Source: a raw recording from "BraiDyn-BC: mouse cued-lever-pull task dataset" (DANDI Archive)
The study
Wide-field calcium imaging of mouse dorsal cortex is combined with behavioural measurements while water-restricted, head-fixed mice learn over 15 sessions to pull a lever after a tone for water. The same mice are also imaged at rest, and under anaesthesia during sensory stimulation.

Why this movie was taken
It is one of many recordings, an excerpt not chosen for what it shows. A female VGluT1-Cre::Ai162 mouse, 164 days old, is awake and satiated after training day 7; no tones or rewards, lever free to pull. GCaMP6s in excitatory neurons is imaged through intact skull: population activity, not single cells. Olfactory bulbs at top, visual cortex at bottom, left hemisphere on the left. Left panel: blue-excited fluorescence, fixed contrast. Right: blue minus violet (calcium-insensitive) dF/F against each pixel's 25th percentile in this clip, -4.5% (black) to +22.8% (white); some blood-flow signal remains on vessels. 199 frames, 0-59.4 s, about 0.3 s apart, each averaging 9 raw frames. Lever pulls: 7.4, 8.3, 13.1, 18.9, 24.1, 24.6-25.2, 38.5, 40.0, 40.5-40.8, 41.8-43.2, 47.4-48.1, 56.6-58.4, 59.2-59.4 s; licks 24.2-24.4 s. Load-sensor movement was highest at about 24-26, 40-44 and 56-59.4 s. No spatial scale.

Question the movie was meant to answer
How does activity across the dorsal cortex vary over time at rest, and does it relate to spontaneous movements?

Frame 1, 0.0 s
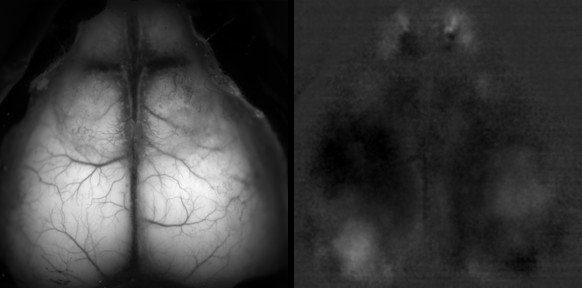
The excitatory neurons of the mouse dorsal cortex are mostly quiet at this moment, with a few regional patches of activity. Through the intact skull we see both hemispheres, from the olfactory bulbs through frontal and motor areas and somatosensory cortex to visual cortex, with retrosplenial cortex along the midline. When these neurons fire, calcium enters and GCaMP6s brightens within a fraction of a second, then fades more slowly. Each pixel therefore pools many cell bodies, dendrites and axons. Areas are coupled through corticocortical, callosal and thalamic connections, and in other awake mice movement and arousal often drive broad activity. The recording asks whether that holds here, in a satiated mouse with no tone or reward.

No lever pull is logged until 7.4 s, and sensorimotor cortex fits that rest: the left side, probably around limb and whisker somatosensory areas, sits at or below its own low baseline. Left posterior cortex, probably visual, is moderately active, as is a weaker, broader patch in right lateral posterior cortex. This asymmetry suggests local ongoing activity rather than a brain-wide arousal event. Both bulbs also show signal, perhaps from sniffing-related input, though uncorrected blood flow could contribute. The raw fluorescence mainly reflects indicator level, illumination and dark absorbing vessels.

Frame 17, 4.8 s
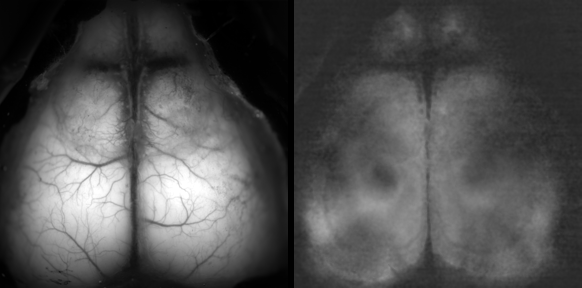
The excitatory network alternates between low activity and broad, nearly symmetric activation within seconds, all before the first logged pull at 7.4 s. By 0.9 s somatosensory cortex on both sides falls below baseline, so the left-right difference in the first note was brief. At 2.4 s medial frontal/motor and retrosplenial cortex rise together in both hemispheres while lateral somatosensory cortex stays low. This fades by 3.3 s, leaving a weaker band in left somatosensory cortex that shrinks to a focal lateral spot by 3.9 s, when frontal cortex has sunk below baseline.

Visual cortex then rises by 4.5 s, led by the right side, and at 4.8 s the activation is wider, reaching frontal, retrosplenial, parietal and lateral posterior cortex. Limb somatosensory cortex, most clearly a small left island, is only weakly raised. Callosal and shared thalamic input probably synchronise the hemispheres, with shifting arousal as a possible driver; small unlogged movements remain possible. The speed and symmetry favour neuronal calcium over residual blood flow. The bulbs follow a different course, bright at 1.5 and 3.3 s but dark at 2.4 s, so they are not simply following the cortex.

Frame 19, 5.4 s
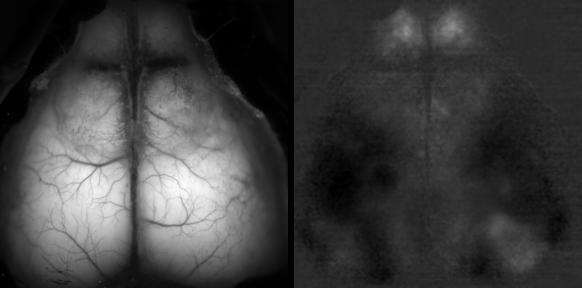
The broad cortical activation collapses almost as fast as it arose, which suggests that excitatory firing dropped together across both hemispheres. By 5.1 s most of the frontal, parietal and retrosplenial signal is gone, and by 5.4 s somatosensory cortex on both sides has sunk below its baseline, more deeply on the left. A shared loss of thalamic or arousal-related drive, or recurrent inhibition after the burst, could do this. The fall, from about 9% to 2% in medial frontal cortex within one 0.3 s step, is steep for slow-decaying GCaMP6s, so imperfect subtraction of the violet signal may exaggerate it.

Right lateral posterior cortex, probably visual, stays active with only a faint left counterpart, so local activity can outlast the shared event. The small left somatosensory island, only weakly raised at the peak, falls below baseline with its surroundings. Both bulbs brighten as the cortex falls, again showing separate dynamics. No pull is logged until 7.4 s, so lever pulling explains neither the rise nor the fall.

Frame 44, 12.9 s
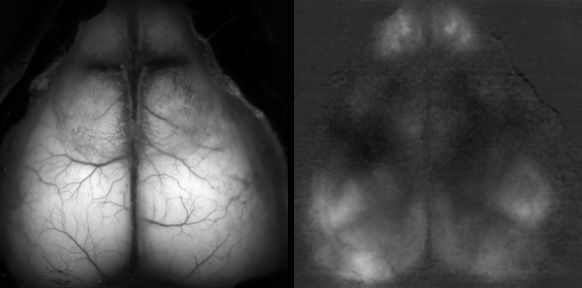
The excitatory network passes through distinct, mostly bilateral patterns, and only some follow the lever. At 6.6 s, before the 7.4 s pull, anterolateral frontal/motor and midline cortex are weakly active while somatosensory cortex stays low on both sides. This could be motor preparation, but one pull cannot show it. With the pulls at 7.4 and 8.3 s the bulbs brighten to about 11%, probably with sniffing, while frontal and retrosplenial cortex fall below baseline by 7.8-8.1 s and only weak bands appear in somatosensory cortex, perhaps limb feedback. Frontal and right lateral posterior cortex revive briefly at 8.4 s, and by 9.0 s most of the cortex is at or below baseline.

Medial frontal and retrosplenial cortex start a broad activation at 9.6 s, with no pull; by 10.5 s it covers most areas but spares right posterior cortex. By 11.7 s activity is concentrated in lateral somatosensory cortex, probably including barrel cortex, stronger on the right; unlogged whisking is one possible driver. By 12.9 s it lies farther back, in posterolateral, visual and retrosplenial cortex, strongest in left visual cortex. Sharp edges along the skull suggest slight motion just before the 13.1 s pull. The bulbs drop below baseline at 10.5 s and rise again by 12.9 s.

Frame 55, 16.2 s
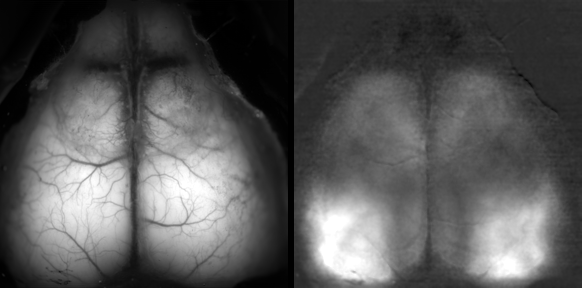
The excitatory network moves from a modest sensory response into the strongest event so far, a bilateral surge in visual cortex. At 13.5 s, just after the 13.1 s pull, somatosensory cortex on both sides brightens in a lateral arc and a more medial, probably limb, region. This fits limb or whisker feedback, but activity was already rising posteriorly before the pull. By 14.4 s it has weakened to a left lateral focus, probably posterior barrel cortex, with fainter right lateral and visual activity, while retrosplenial cortex is back at baseline.

Anterolateral frontal cortex rises on both sides from 15.0 s and reaches about 5% by 15.9 s. Right visual cortex climbs alongside it from 15.3 s while its left counterpart stays near or below baseline; by 16.2 s both visual areas reach about 18-20% and exceed the display range in places. Shared thalamic or callosal drive could recruit both sides, perhaps with an arousal shift or eye movement. No pull is logged near the surge, but vessel and skull edges hint at slight motion, so unlogged movement is possible. The bulbs peak around 14.1 s, following the pull, and are dark at 16.2 s, so the surge excludes them.

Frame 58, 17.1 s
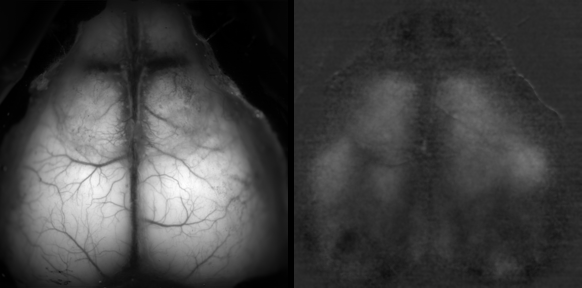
The visual-cortex surge ends within about a second, and the remaining excitatory activity lies in frontal/motor and somatosensory cortex. Visual cortex is already dimming at 16.5 s while frontal/motor cortex on both sides brightens to its peak. By 16.8 s a weaker, nearly even activation covers both hemispheres. By 17.1 s most visual and retrosplenial cortex is near baseline, with a left visual patch below it, where the surge had been strong. Recurrent inhibition or loss of thalamic drive could silence visual neurons; the fall is steep for GCaMP6s, so imperfect violet correction may deepen it.

Lateral somatosensory cortex, probably including barrel cortex, now stands out, most strongly on the right, with a smaller, more medial, possibly limb focus on the left. Frontal cortex peaks after visual cortex and outlasts it, but anterolateral frontal neurons were already active before the surge, so this is not a simple back-to-front spread; staggered shared inputs fit as well as corticocortical recruitment. No pull is logged until 18.9 s; unlogged whisking could sustain the somatosensory signal. The bulbs stay low after a slight rise at 16.5 s.

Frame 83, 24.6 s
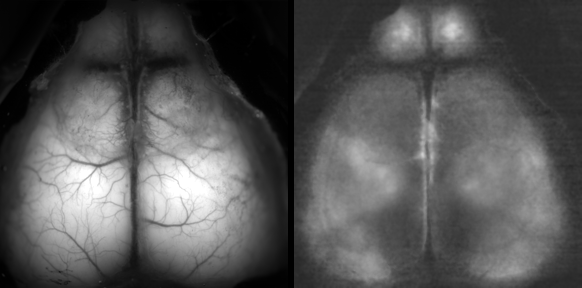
The excitatory network swings between opposing states, producing its largest visual surge so far between pulls, then enters a broad activation during the first movement bout. At 18.3-18.6 s, before the 18.9 s pull, paired medial somatosensory foci, probably limb areas, are active while visual cortex is below baseline. In the 0.3 s average that contains the pull, left visual cortex jumps to about 11% without its right partner and limb areas rise modestly on both sides; by 19.2 s the bulbs are bright and frontal cortex is slightly below baseline. Right visual cortex takes over from 19.5 s.

Anterolateral frontal cortex builds from 19.5 s, and at 20.4 s, 1.5 s after the pull, visual cortex surges on both sides to about 18-21%. Visual activity fades by 21.0 s, but frontal neurons keep firing strongly until about 22 s while limb areas stay below baseline. A lateral, probably barrel, focus lasts to 23.1 s, stronger on the left.

From 24.0 s, with pulls, licks and high load-sensor movement, midline frontal cortex and then limb areas rise; at 24.6 s nearly all dorsal cortex is raised, most in limb somatosensory cortex, slightly more on the left. Sensory feedback plus arousal probably combine. The bulbs brighten too, perhaps through sniffing. Bright midline vessels, peaking at 24.3 s, suggest brain movement or a vascular change contributes.

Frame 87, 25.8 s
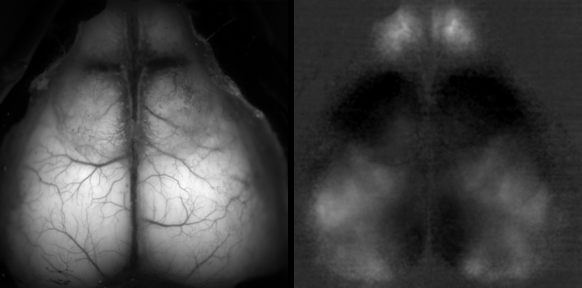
The excitatory network narrows from broad activation to posterior sensory activity while frontal/motor cortex shuts down on both sides. The frontal decline begins by 24.9 s, during the 24.6-25.2 s pull, crosses baseline by 25.5 s and reaches about -4% by 25.8 s; retrosplenial cortex sinks too. Limb somatosensory cortex instead holds at about 10-13% on both sides through 25.2 s, slightly stronger on the left. Mice in this study are trained to pull with the right forelimb, so a left bias fits paw feedback, but the right side's strong activity points to whole-body movement as well. As the pull ends, activity in these limb areas fades, leaving a more lateral focus, probably posterior barrel cortex and strongest on the left, alongside persisting visual activity.

Continuing body or whisker feedback could sustain the sensory areas, since load-sensor movement averages high over 24-26 s, while frontal neurons may lose drive or be inhibited. The midline vessel signal fades between 24.3 and 25.5 s without any sideways shift of the brain, so brief axial movement or a change in sinus blood volume is a more likely source; movement-evoked blood flow may also exaggerate the frontal drop. The bulbs peak around 24.9-25.5 s, then dim, outlasting frontal activity, possibly with sniffing.

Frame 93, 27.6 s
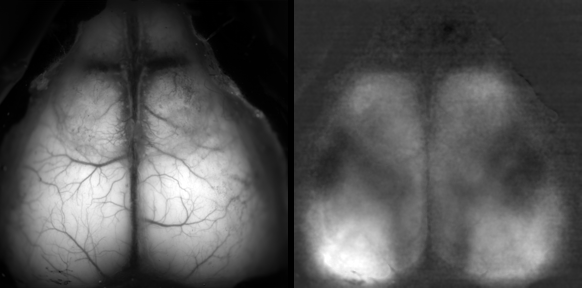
The excitatory network falls nearly silent after the movement bout, then restarts as a bilateral visual-cortex surge. Visual activity goes first, largely gone by 26.1 s, while lateral somatosensory cortex, strongest on the left, outlasts it briefly. By 26.7 s visual, retrosplenial and lateral somatosensory cortex are well below baseline. This timing fits loss of movement feedback as the load-sensor bout ends, though delayed movement-evoked blood flow could deepen the trough.

At 27.0 s medial frontal and retrosplenial cortex rise weakly together with a left visual patch; the midline band fades by 27.3 s while the patch persists. By 27.6 s visual cortex surges on both sides, far more strongly on the left, with frontal/motor cortex active and lateral somatosensory cortex still low. This resembles the 16.2 s event, but there the right side led, so neither hemisphere is a fixed initiator. Shared thalamic or arousal-related drive is plausible, with no pull near. The bulbs fade by 26.7 s and do not join.

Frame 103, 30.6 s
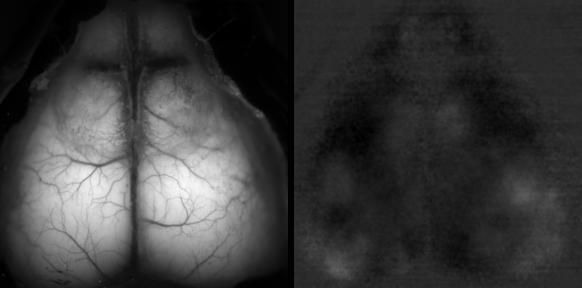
The visual-cortex surge does not simply end; visual neurons re-engage in weaker pulses before excitatory activity falls almost everywhere. Visual cortex dims sharply by 28.2 s, but frontal/motor activity continues on both sides while somatosensory cortex sinks, lowest near 28.5 s. By 29.1 s most anterolateral frontal activity has gone, whereas visual cortex is bright again on both sides, now with retrosplenial cortex. Somatosensory cortex partly recovers by 29.7 s, and posterior visual activity strengthens once more at 30.0 s, most focally on the left.

By 30.6 s most of the cortex is at or below baseline, leaving small left posterior visual and right lateral foci, the latter perhaps posterior barrel or neighbouring association cortex. Recurrent thalamocortical excitation checked by inhibition could produce such pulses, with a shared loss of drive ending them. No pulls are logged here, so lever movement is not needed for this sequence, although whisking or eye movements remain possible. The bulbs stay low throughout.

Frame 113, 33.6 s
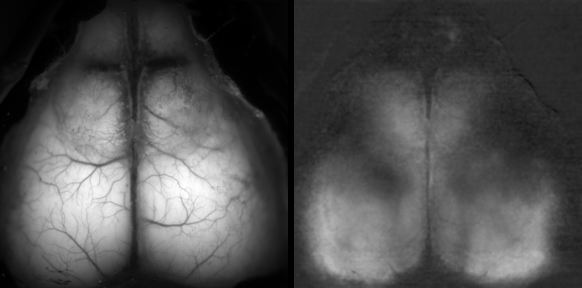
The excitatory network restarts from near silence and shifts between visual-frontal dominance and limb somatosensory dominance. By 31.2 s medial frontal cortex fires on both sides with a ring of posterior cortex around a quieter patch, probably within primary visual cortex, while anterolateral cortex is below baseline. At 31.5 s visual cortex surges, strongest on the left; by 32.1 s it has faded and broad frontal/motor cortex leads. Medial frontal activity came first, so this is not a simple back-to-front spread.

Paired, probably limb, somatosensory areas dip just below baseline at 32.1 s while frontal cortex is active. At 32.4 s nearly all cortex rises together, these areas included, and by 33.0 s they are the main active cortex, with a left lateral focus, because the rest has fallen. At 33.6 s they have changed little, at about 3-4%, but visual cortex has risen to about 11-12% and medial frontal cortex to 6-8% around them. The limb areas therefore lose dominance rather than switch off, which suggests separately varying drive more than strict mutual inhibition. No pull is logged, but small limb movements are possible, since skull edges hint at motion. The bulbs brighten at 32.7-33.0 s, with the limb phase, perhaps through sniffing.

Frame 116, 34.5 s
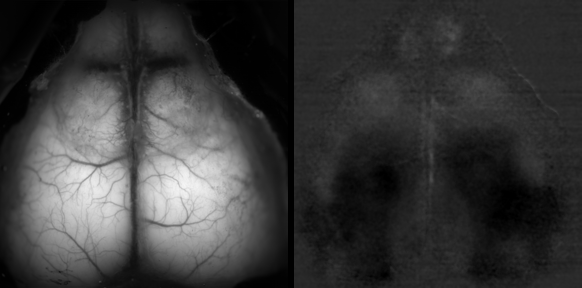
The excitatory network runs again from visual to frontal activity, then shuts down across most sensory cortex within a second. By 33.9 s visual cortex has dimmed sharply while frontal/motor cortex strengthens and widens on both sides, and retrosplenial cortex stays active. The visual-then-frontal order recurs, but medial frontal neurons were already active at 33.6 s, so staggered shared drive remains as plausible as corticocortical spread.

At 34.2 s paired lateral foci, probably barrel or neighbouring somatosensory cortex, brighten briefly as frontal activity fades; unlogged whisking could cause this. The left, probably limb, area stays suppressed throughout. By 34.5 s somatosensory and visual cortex are well below baseline on both sides, while retrosplenial cortex is near baseline and anterolateral frontal cortex keeps a weak signal. Lost thalamic drive or recurrent inhibition could end the event, though imperfect violet correction may deepen the trough. The bulbs dip at 33.9 s and brighten as cortex falls. No pull is logged.

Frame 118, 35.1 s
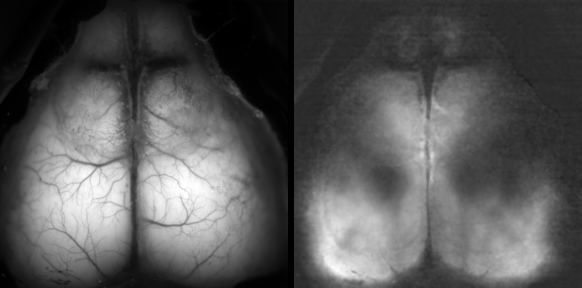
The excitatory network restarts from its trough as another bilateral visual-cortex surge, with medial frontal/motor and retrosplenial cortex joining within about 0.3 s. At 34.8 s only small posterior visual foci have risen, most strongly in left posterolateral cortex, while anterolateral frontal cortex strengthens slightly. By 35.1 s activity fills visual cortex on both sides, brightest along the left posterolateral margin, and frontal activity is strongest near the midline. Local recruitment from these foci is possible, but such rapid, distant co-activation also fits shared thalamic or arousal-related drive.

Somatosensory cortex is suppressed at 34.8 s and lags at 35.1 s, most clearly in the left, probably limb, island and a broader right region. The limb areas nevertheless climb from about -4% to about +4% with the surge, so they join it weakly rather than move against it. A quieter patch within left visual cortex resembles the ring at 31.2 s, perhaps reflecting unequal drive to visual subregions. The bulbs do not share the surge. No pull is logged until 38.5 s, so lever movement is an unlikely trigger, though eye or whisker movements remain possible.

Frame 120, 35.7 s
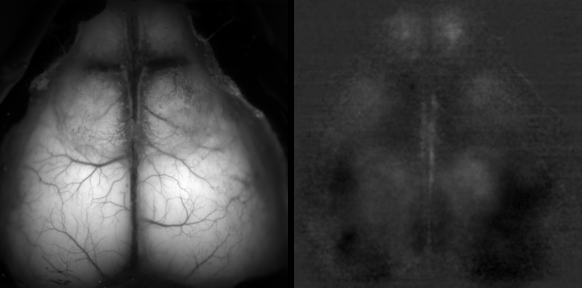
The visual-frontal surge shuts down almost as fast as it formed, leaving only faint limb and frontal activity. By 35.4 s visual, medial frontal and retrosplenial neurons have lost most of their signal together, leaving weak activity in left visual and medial frontal cortex. Unlike several earlier surges, frontal cortex does not strengthen as visual cortex fades, so frontal outlasting of visual activity is not obligatory.

By 35.7 s right lateral posterior cortex and small left lateral and visual foci are below baseline, while a weak right medial patch, probably limb somatosensory or parietal, and anterolateral frontal areas on both sides sit slightly above it. Feedback inhibition or withdrawn thalamic drive could end the surge, with imperfect violet correction deepening the trough. The left visual focus matches the patch that was quieter during the surge, suggesting persistently weaker drive or a local optical effect. The bulbs rise only by a percent or two as the cortex falls. No pull is logged.

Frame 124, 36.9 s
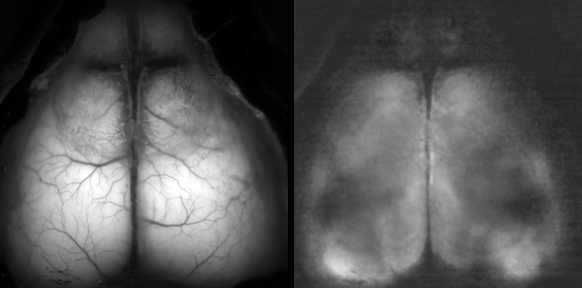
The excitatory network rebuilds from front to back this time, ending in broad bilateral activation. By 36.0 s anterolateral frontal/motor cortex fires on both sides while most visual cortex stays below baseline. This frontal signal then weakens and spreads toward the midline, and by 36.6 s limb, parietal and retrosplenial cortex have risen to about 5-6% as posterolateral visual foci appear, clearest on the right. At 36.9 s nearly all dorsal cortex is active, strongest in medial frontal and retrosplenial cortex and in visual foci on both sides, the visual foci now led by the left. Lateral areas, probably barrel cortex, lag on both sides.

Frontal-to-posterior corticocortical projections could carry this sequence, but staggered thalamic or arousal-related drive is as plausible, since the right posterolateral margin was already rising at 36.0-36.3 s. No pull comes until 38.5 s, so lever movement does not explain the event; skull edges hint at slight motion, leaving unlogged movement possible. The bulbs stay near 1-2% throughout, so they neither join nor clearly oppose the activation.

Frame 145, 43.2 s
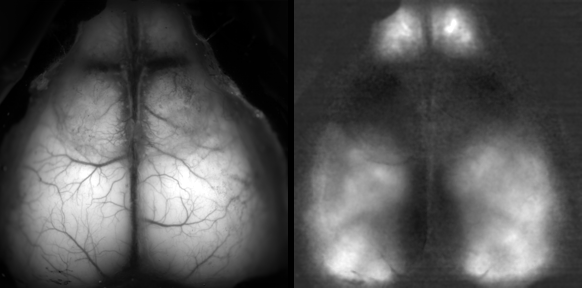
The excitatory network switches from a broad resting activation to a sustained sensory state during the second large movement bout, with frontal/motor cortex falling to or just below baseline. At 37.8 s nearly all cortex is active, with limb somatosensory areas and central visual patches relatively quiet. By 38.7-39.0 s, just after the 38.5 s pull, this has inverted: the limb areas lead on both sides and the bulbs brighten.

The limb and visual areas then stay active through 43.2 s, unlike the brief resting surges, which fits repeated limb feedback plus arousal. The left side is stronger at 40.2-40.5 s, as expected for the right forelimb these mice are trained to use, but the right limb area equals or slightly exceeds it by 41.4 s and visual cortex is strong on both sides by 43.2 s. Part of lateral somatosensory cortex drops to about -1% at 42.0 s, then recovers, so it follows separate input, perhaps whisking. Retrosplenial cortex falls from about 8% to near baseline by 39.0 s, recovers partly around 40.5 s, most on the left, and is back near baseline by 42.0 s.

This repeats the 25.5-25.8 s pattern, strengthening its link to movement. In other awake mice, anterolateral frontal activity also loses its strong resting fluctuations while paw areas are active during locomotion (PMC10592480). Movement-evoked blood flow could still deepen so sustained a drop. The bulbs, dimmer around 41.7-42.0 s, otherwise join this state, probably through sniffing.

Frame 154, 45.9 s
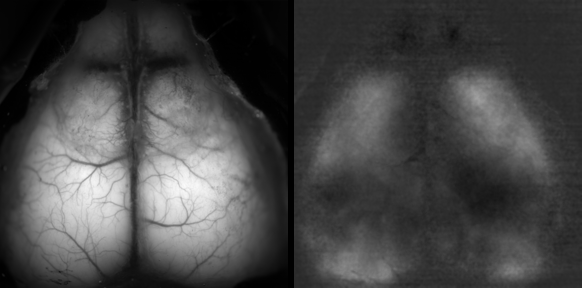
The excitatory network leaves the movement state as the second bout ends, and its areas switch off in sequence while frontal/motor cortex comes back. After the 41.8-43.2 s pull, limb somatosensory activity weakens by 43.8 s and is mostly gone by 44.1 s, as load-sensor movement subsides. This fits lost limb feedback. The bulbs, still bright at 43.8 s, are below baseline by 44.4 s, perhaps as sniffing stops.

Anterolateral frontal cortex rises on both sides from 44.1 s, and retrosplenial cortex recovers by 44.4 s. So quick a return makes slow blood flow alone an unlikely cause of their earlier drop and favours released inhibition or restored drive.

Visual cortex stays strong until 45.0 s and dims by 45.6 s, outlasting limb activity, the reverse of the first bout's ending; lingering arousal or eye movements could sustain it. By 45.9 s activity forms paired frontal bands reaching anterolateral, possibly orofacial, somatosensory cortex, while more posterior somatosensory cortex is suppressed, most deeply on the right.

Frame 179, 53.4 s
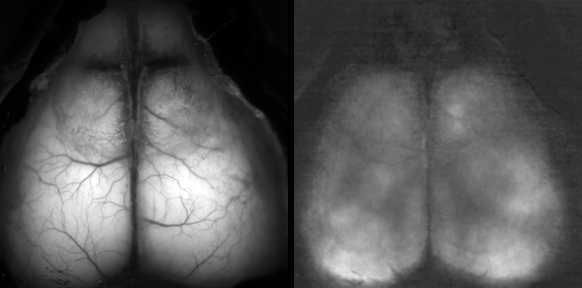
The excitatory network passes through a frontal state, a brief movement state and a midline state, then builds a broad activation without a pull. At 47.1 s, before the pull, anterolateral frontal cortex and lateral bands, probably orofacial or barrel cortex, stay active while limb and visual areas are deeply suppressed. By 48.3 s, just after the 47.4-48.1 s pull, this has inverted: frontal cortex is below baseline, visual and weaker somatosensory areas are active, and the bulbs are bright. This third such switch strengthens the movement link.

By 49.8 s medial frontal and retrosplenial cortex fire together along the midline while lateral somatosensory cortex is suppressed, fitting their known reciprocal connections or shared thalamic drive. A right lateral focus, probably barrel cortex, appears by 51.0 s and strengthens by 52.2 s, when left posterior cortex is active but right visual cortex lags. By 53.4 s both hemispheres are active, visual cortex most. Rising arousal or unlogged whisking could contribute; the bulbs stay low.

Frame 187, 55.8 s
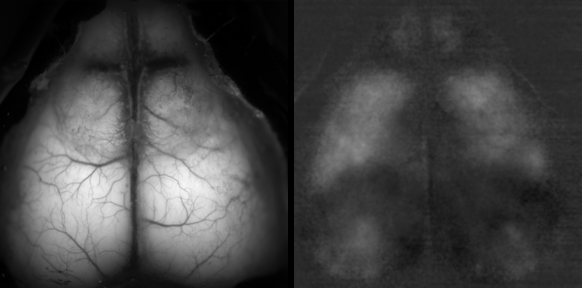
The excitatory network produces two activation pulses, then collapses into a frontal-lateral state about a second before the next pull at 56.6 s. By 53.7 s visual cortex has dimmed slightly, while paired lateral foci, probably barrel cortex, and medial frontal and retrosplenial cortex strengthen. The lateral foci, stronger on the right, outlast the midline signal through 54.3 s; unlogged whisking could drive them.

At 54.6 s visual cortex surges again, one of the strongest events of the recording so far, reaching about 21% on the left against 14% on the right, while the right side peaks in a band behind its barrel focus. Limb areas rise to only about 8-9%. Shared thalamic drive could recruit both hemispheres, with local excitability setting this asymmetry.

By 55.5 s limb, parietal and retrosplenial cortex have fallen close to baseline, and retrosplenial cortex is just below it by 55.8 s, leaving weak visual patches and anterolateral frontal-to-lateral bands on both sides. This resembles 47.1 s, also before a pull, but similar frontal activity at 21.0 and 36.0 s preceded none closely, so motor preparation remains only a possibility. The bulbs stay near 2% throughout this collapse.

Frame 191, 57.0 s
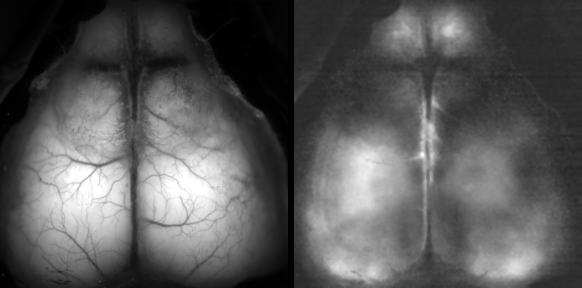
The excitatory network switches into the movement state for the fourth time, around the start of the 56.6 s pull. At 56.1 s frontal-lateral activity is fading on both sides and a right visual focus has risen slightly, but limb cortex and bulbs have not changed. In the average beginning at 56.4 s, which probably includes the pull, visual cortex and both bulbs rise and limb somatosensory cortex reaches about 5%. Body movement, arousal and sniffing probably engage these areas together; the timing cannot show that they precede the lever, since movement is averaged over 2 s.

Limb somatosensory cortex then strengthens steeply through 57.0 s, far more on the left, about 16% against 10%, fitting paw feedback. The left bias recurs from 24.6 and 40.2 s and is what the right-forelimb pull taught in this study would predict, though the paws are unseen. Anterolateral frontal cortex falls to about 1% and right lateral, probably barrel, cortex stays low, while medial frontal and retrosplenial cortex rise modestly, to about 3-7%. The recruitment is therefore broad but uneven, not uniform arousal. Bright midline vessels, as at 24.6 s, appear without any sideways shift of the brain, so axial movement or a change in sinus blood volume may contribute there.

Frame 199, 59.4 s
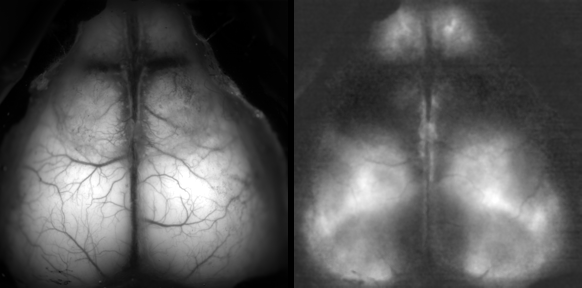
The excitatory network holds the movement state to the end of the clip, but its focus shifts within the sensory cortex. The left limb area leads through 57.6 s, about 13% against 9%; its right partner matches it by 58.2 s and slightly exceeds it by 58.5 s. The left bias at 57.0 s was again brief, so feedback from the right forelimb trained in this study cannot explain the whole response. From 58.2 s a band along the border between somatosensory and visual cortex, probably trunk and posterior parietal or higher visual areas, brightens on both sides to about 20% and stays strong to 59.4 s.

It strengthens as the pull ends at 58.4 s, before the 59.2 s pull, so lever displacement alone does not drive it; continuing body movement, which the load sensor registers, and arousal probably do. Anterolateral frontal cortex sits at about baseline, far below the sensory areas, and retrosplenial cortex is only modestly raised, at about 4-6%; movement-evoked blood flow may lower both. The bulbs dim at 58.2-58.5 s and recover, so they are not locked to the cortex. The midline vessel signal peaks at 58.2 s and weakens sharply by 58.8 s, though it stays faintly visible, while the band persists, so the vessels' source does not explain the band.

